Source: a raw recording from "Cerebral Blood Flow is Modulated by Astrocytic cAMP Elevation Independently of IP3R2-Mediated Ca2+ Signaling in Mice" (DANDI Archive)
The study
The authors ask whether raising cAMP in astrocytes, which wrap the brain's blood vessels, changes vessel diameter, and whether this needs calcium release through the IP3 receptor type 2. The bacterial enzyme bPAC, which makes cAMP under blue light, was expressed in mouse cortical astrocytes by AAV. Astrocyte cAMP, astrocyte calcium or labelled plasma was imaged, mostly through thinned skull.

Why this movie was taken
It is one of many recordings, from the control group compared with bPAC mice. Female C57BL/6j mouse, 11 weeks, ketamine-xylazine anaesthesia; somatosensory cortex from above, one-photon macroscope. Left: fluorescence of a red astrocyte calcium indicator (brighter when calcium rises); vessels are dark and single cells unresolved. Right: smoothed change from the first 14 s (mid-grey none, white brighter, black dimmer; -20% to +20%). A 25 ms blue-light pulse is expected at about 14 s, but this time is taken from other recordings and is not stored or clearly visible here. The clip runs 0 to 89.4 s in 150 frames, about 0.6 s apart, each averaging 3 raw frames; it is an excerpt. Scale not recorded. Motion and bleaching are uncorrected; blood volume, movement and bleaching also alter brightness. It may be uneventful.

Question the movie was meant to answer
In a control mouse, does the astrocyte calcium signal change after a brief blue-light pulse, and if so when and where?

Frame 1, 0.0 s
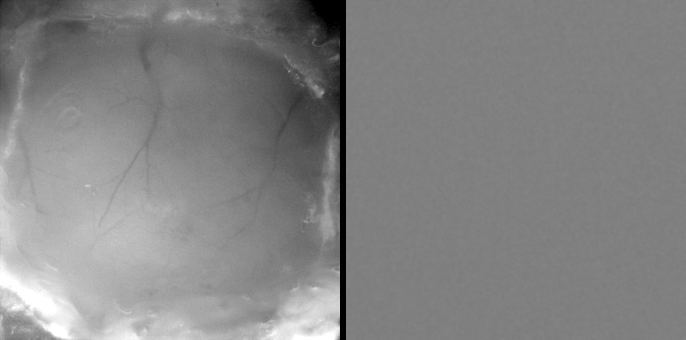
Cortical astrocytes tile the somatosensory cortex here, their endfeet wrapping the arterioles, capillaries and veins, and their resting calcium sets the diffuse glow across the window. At this scale the indicator reports the pooled calcium of many cells and their fine processes. The branching surface vessels appear dark because blood carries no indicator and haemoglobin absorbs light; this frame alone doesn't separate arteries from veins.

In astrocytes generally, Gq-coupled receptors, for example those for noradrenaline or ATP, drive IP3 production, and IP3 receptor type 2 then releases calcium from the endoplasmic reticulum. Cyclic AMP is a partly separate signal that may interact with this release and with vessel tone. In bPAC mice, blue light raises astrocyte cAMP directly. This control animal presumably lacks the enzyme, so the pulse expected near 14 s tests whether light itself, or spontaneous activity, moves calcium. Ketamine-xylazine probably favours quiet, since anaesthesia is known to suppress astrocyte calcium events.

The astrocyte population is now at baseline: the change map is nearly uniform mid-grey, in the close-up too, with no focus of raised calcium and no vessel-shaped change. Uneven raw brightness across the cortex probably reflects expression, illumination and bone thickness, so it can't be read as regional differences in calcium.

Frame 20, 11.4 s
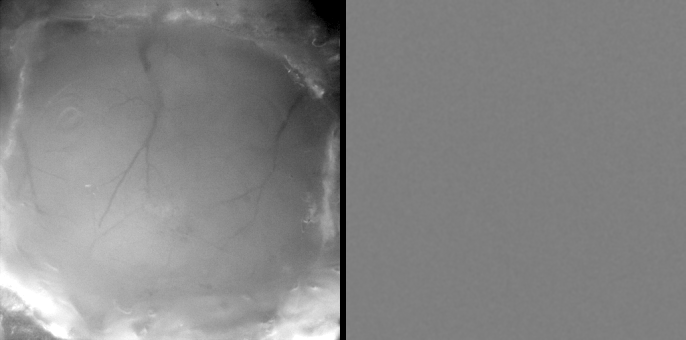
The cortical astrocytes stayed at rest through these 11 s before the expected pulse. The change map remains near mid-grey, with only fine grain, so no calcium rise spread across the network, and none grew at a focus or along a vessel. Because these seconds belong to the map's own reference period, their average reads as zero by construction; still, a large, brief surge should have stood out, and the pooled signal wavers by no more than about 0.3%. Within that range it already slopes down, by roughly 0.02% per second, so a slow dimming is under way before any light is expected. Bleaching of the indicator is the simplest reason.

This steadiness fits little synchronised IP3-driven release under ketamine-xylazine, though it doesn't prove the cells are silent. Small calcium events in single processes or endfeet are probably averaged away here. The surface vessels also keep their courses and contrast, with no vessel-shaped change that would suggest a large shift in calibre or blood volume. The astrocytes therefore offer a nearly stable baseline, against which a sizeable change after about 14 s would be recognisable, although not automatically attributable to calcium.

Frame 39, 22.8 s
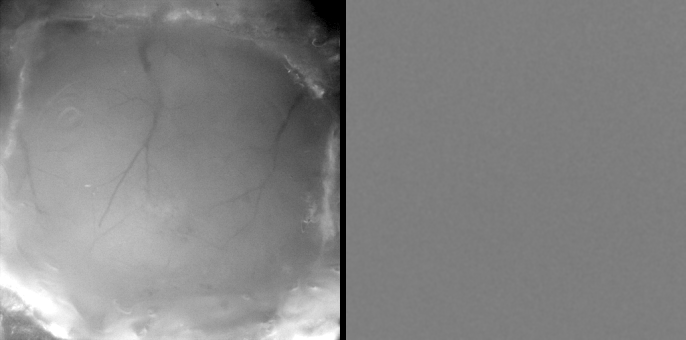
The astrocyte population shows no calcium response through the roughly 9 s after the expected pulse. The change map stays near mid-grey from 15.0 to 22.8 s, without a focus, spreading wave or vessel-shaped rise. Because these seconds fall outside the reference period, the missing rise now counts as evidence. The cortex only carries on the slow dimming that began earlier, reaching about 0.5% below baseline, and no step marks 14 s.

In other work, IP3-driven astrocyte calcium surges can peak within several seconds of a stimulus (PMC4804173), so a large, synchronised response of that kind should have begun by now. Its absence fits a control cortex in which blue light has no enzyme to drive cAMP production, and suggests that light or heat alone doesn't strongly recruit the network. In mice without light-sensitive proteins, trains of blue light likewise didn't raise astrocyte endfoot calcium, although they dilated arterioles under ketamine-xylazine (PMC5290324). The pulse itself isn't visible, however, so its delivery remains an assumption, and small endfoot events or a slower response are not excluded. The surface vessels keep their pattern, and the largest trunk holds its width to within about 5%, so no such dilation shows at this resolution; a single 25 ms pulse is also far less light than those trains.

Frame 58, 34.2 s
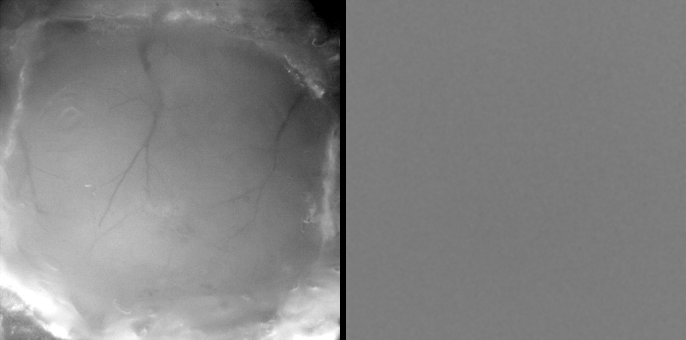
The astrocytes still show no calcium rise by 34.2 s, about 20 s after the expected pulse, so the slower response left open at 22.8 s now looks less likely, at least in a large or synchronised form. The change map stays close to mid-grey, with no focus, spreading front or vessel-shaped signal. At most it drifts very slightly darker across the whole cortex, probably by 1% or less.

A dimming this weak, gradual and diffuse has no clear onset and is probably bleaching of the indicator. A small fall in resting calcium, or a little more absorbing blood in the tissue, could look the same, and this channel can't separate them. The surface vessels keep their branching pattern without obvious dilation, which gives no support for a large change in blood volume, though capillaries are unresolved. If the light was delivered, these control astrocytes didn't answer it with network-wide calcium release.

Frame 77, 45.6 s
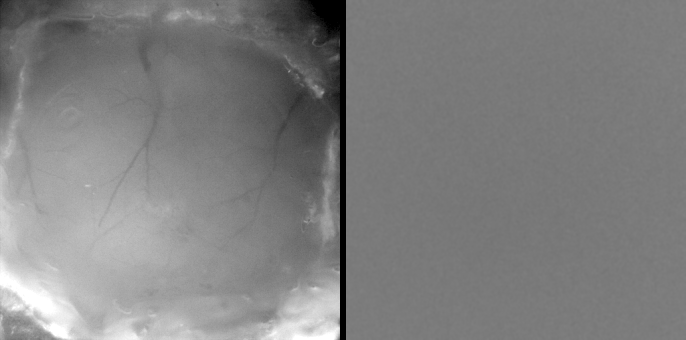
The astrocyte population remains without a calcium response through 45.6 s, about 31 s after the expected pulse. The change map shows no local rise, travelling front or vessel-shaped signal, only a very slight, diffuse dimming that continues the earlier drift without a step or recovery. Its persistence favours slow indicator bleaching, though a gradual fall in resting calcium or a small rise in absorbing blood would be hard to tell apart from it.

The window now extends well past the first seconds in which Gq-driven release usually peaks in other work. It therefore also argues against a large delayed rise, such as one that would follow slow neuromodulator release or a secondary response to altered blood flow. The surface vessels keep their course and approximate calibre, so the movie gives no sign of a vascular change that could mask a big calcium signal. Brief events confined to single endfeet remain below what this pooled signal can reveal.

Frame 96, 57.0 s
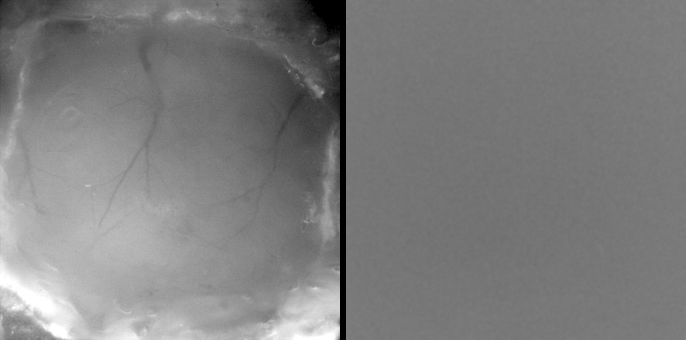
The astrocyte population stays without a calcium rise through 57.0 s, about 43 s after the expected pulse. No focus, travelling front or vessel-shaped signal appears in the change map; the cortex continues its faint dimming, now about 1.6% below baseline in the middle of the window. The one abrupt change, a drop of about 0.3% near 49-50 s, appears almost as strongly over the surrounding bone and even in the dark corner of the view, so it probably comes from the lamp or camera and not from the cells.

The slow dimming is deeper over the middle of the window than near its upper margin, where it is about 1.2%. Uneven bleaching could produce this, since more strongly lit indicator loses a larger fraction of its signal. A slow fall in resting calcium or a little more absorbing blood in the tissue remains possible. The surface vessels keep their pattern and show no obvious dilation, so nothing here favours a large vascular cause.

The continued quiet mainly extends the negative result: neither a late response nor a large spontaneous calcium wave has recruited these anaesthetised astrocytes.

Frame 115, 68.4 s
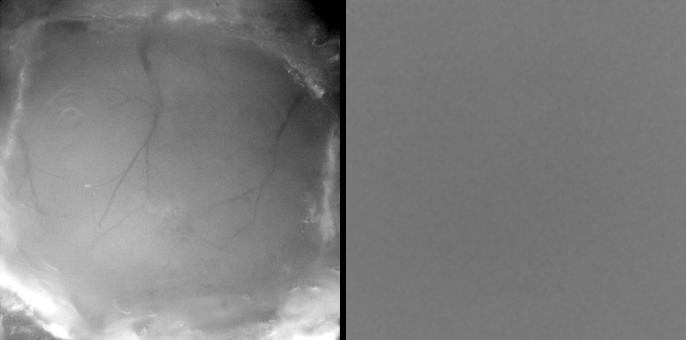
The astrocyte population remains quiet through 68.4 s, about 54 s after the expected pulse, with no focal rise, travelling front or vessel-shaped signal. The faint dimming deepens slowly, to about 1.8% below baseline over the middle of the cortex.

The pattern of this dimming now says something about its source. It is deepest over the exposed cortex and fades outward, reaching only about 1.1% over the lower margin of bone and mounting material, although that margin is the brighter of the two. A lamp that weakened evenly would dim the bone at least as much, so the loss follows the tissue that carries the indicator. Its extension past the margin need not mean a source outside the brain, because light from labelled astrocytes scatters into the bone. Bleaching of the indicator therefore looks likelier than lamp drift, while a slow fall in astrocyte calcium would produce nearly the same map.

The surface vessels keep their course without obvious dilation. The control cortex thus still gives no sign of network-wide calcium release; small endfoot events remain untested.

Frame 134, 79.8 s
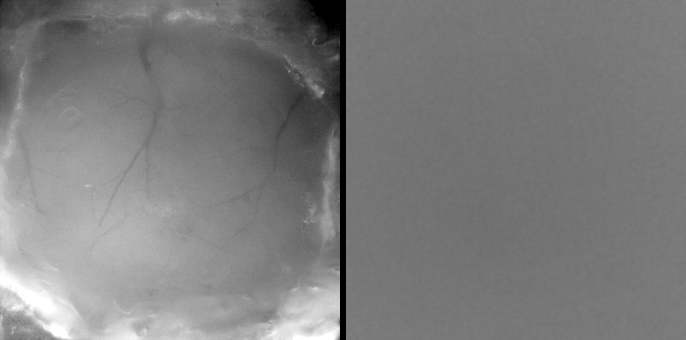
The astrocyte population remains without any calcium rise through 79.8 s, about 66 s after the expected pulse. The change map shows no focal rise, spreading front or vessel-shaped signal, and the faint dimming is about 2% below baseline over the middle of the cortex, with differences between successive moments no larger than the grain.

The dimming remains smooth and slightly deeper over the middle and lower cortex than toward the upper margin. The surface vessels darken no more than the tissue beside them and, if anything, about 0.1% less. Extra blood or dilation should have darkened them more, so this fits indicator in the surrounding astrocytes losing its glow, most simply by bleaching. A small fall in resting calcium is not excluded.

A minute of quiet makes a delayed, network-wide release of stored calcium unlikely in this control cortex. The surface vessels also show no obvious dilation. A shift of several percent across many astrocytes should have been visible, but a sub-percent change or isolated endfoot activity could still be hidden by drift and pooling.

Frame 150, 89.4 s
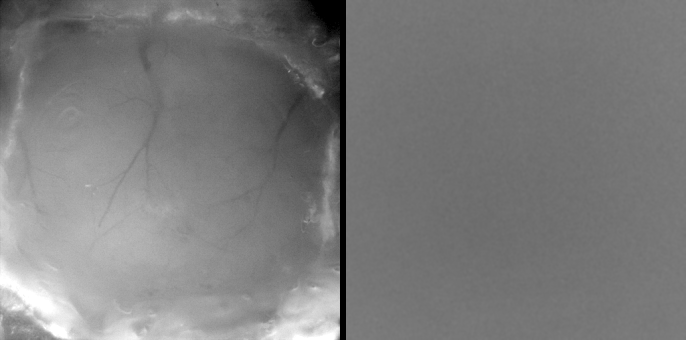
The astrocyte population ends the clip as it began, with no visible calcium response through 89.4 s, about 75 s after the expected pulse. No focus, front or vessel-shaped signal forms over these last 10 s. The diffuse dimming reaches about 2.4% below baseline over the middle of the cortex, still falling at the same slow pace and without recovery, so bleaching of the indicator still explains it best.

For this control animal the answer is therefore negative: neither light, if it was delivered, nor spontaneous activity produced a large, synchronised calcium release. That is what cortex presumably lacking bPAC should do. Ketamine-xylazine probably adds to the quiet: in a recording from the same mouse awake, about a week younger and given a longer pulse, the cortex brightened twice by roughly 9% for several seconds, well after the light had ended. The indicator can thus report large events in this animal. The surface vessels keep their pattern without obvious dilation.

One recording can't show that the IP3 receptor type 2 pathway was able to respond here, because nothing visibly challenged it. Group comparison with bPAC mice, after drift correction, would be needed to attribute any calcium change to astrocyte cAMP.

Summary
Cortical astrocytes surround vessels with their endfeet, and in other work Gq-coupled receptors raise their calcium through IP3 and IP3 receptor type 2. Cyclic AMP is a partly separate signal, which bPAC would raise under blue light; this control presumably lacks the enzyme. The indicator pools calcium from many cells and processes.

From 0 to about 14 s the astrocyte population held a nearly steady baseline, partly by construction of the change map, though a dimming of roughly 0.02% per second had already begun. From 15.0 to 22.8 s, after the expected pulse, no focus, front or vessel-shaped rise appeared. The dimming ran on at about 0.03% per second, to about 0.8% below baseline over the cortex at 34 s, 1.6% at 57 s and 2.4% at 89.4 s. Its only abrupt change, a drop of about 0.3% near 49-50 s, was shared by bone and the dark corner and probably came from the lamp or camera. Bleaching of the indicator best explains the slow part, although falling calcium could contribute. The surface vessels kept their pattern without obvious dilation. The network therefore stayed quiet, probably helped by ketamine-xylazine.

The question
The control astrocytes showed no visible calcium response after the expected pulse, at any time or place in the window. The movie answers this partly. The absence of a rise at 15.0-22.8 s argues against a prompt, synchronised response of several percent, and that from 34.2 to 89.4 s against a large delayed one. The slow dimming predates 14 s and makes no step there, so I don't count it as a response. For comparison, one bPAC mouse from the same study brightened by about 35% over the cortex, peaking about 7 s after its expected pulse, while three other anaesthetised control recordings, one of them from this mouse, showed no such rise. Pulse delivery is assumed, and drift and pooling could hide sub-percent changes or isolated endfoot events. One animal can't represent the control group.

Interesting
1. The dimming is deepest over the cortex (about 2.4%) and weaker over the brighter bone (about 1.4%), and the vessels dim slightly less than their surroundings. Awake brightening in the same mouse spreads onto the bone in a similar proportion, presumably by scatter. This suggests lost indicator light, by bleaching or falling calcium, more than lamp drift or added blood; I'm moderately sure. Imaging without the pulse at several excitation powers, with a calcium-insensitive red reporter, would separate the two.

2. No spontaneous astrocyte calcium wave appeared in 89 s, yet the same mouse, awake and about a week younger, showed two rises of roughly 9%. Weak indicator is therefore an unlikely reason, and anaesthesia a likely one, perhaps through reduced noradrenergic drive; I'm fairly sure of the absence, less of the cause. A Gq agonist under the same anaesthesia would show whether these cells can still respond.

3. No vessel-shaped fluctuation larger than about 0.1% marked the change map. In other work, arterioles often oscillate near 0.1 Hz (PMC11023696), so vasomotion may be weak here, or too small to see through the smoothing; confidence is low. Line-scans of labelled plasma, with spectra of arteriole diameter, would tell.

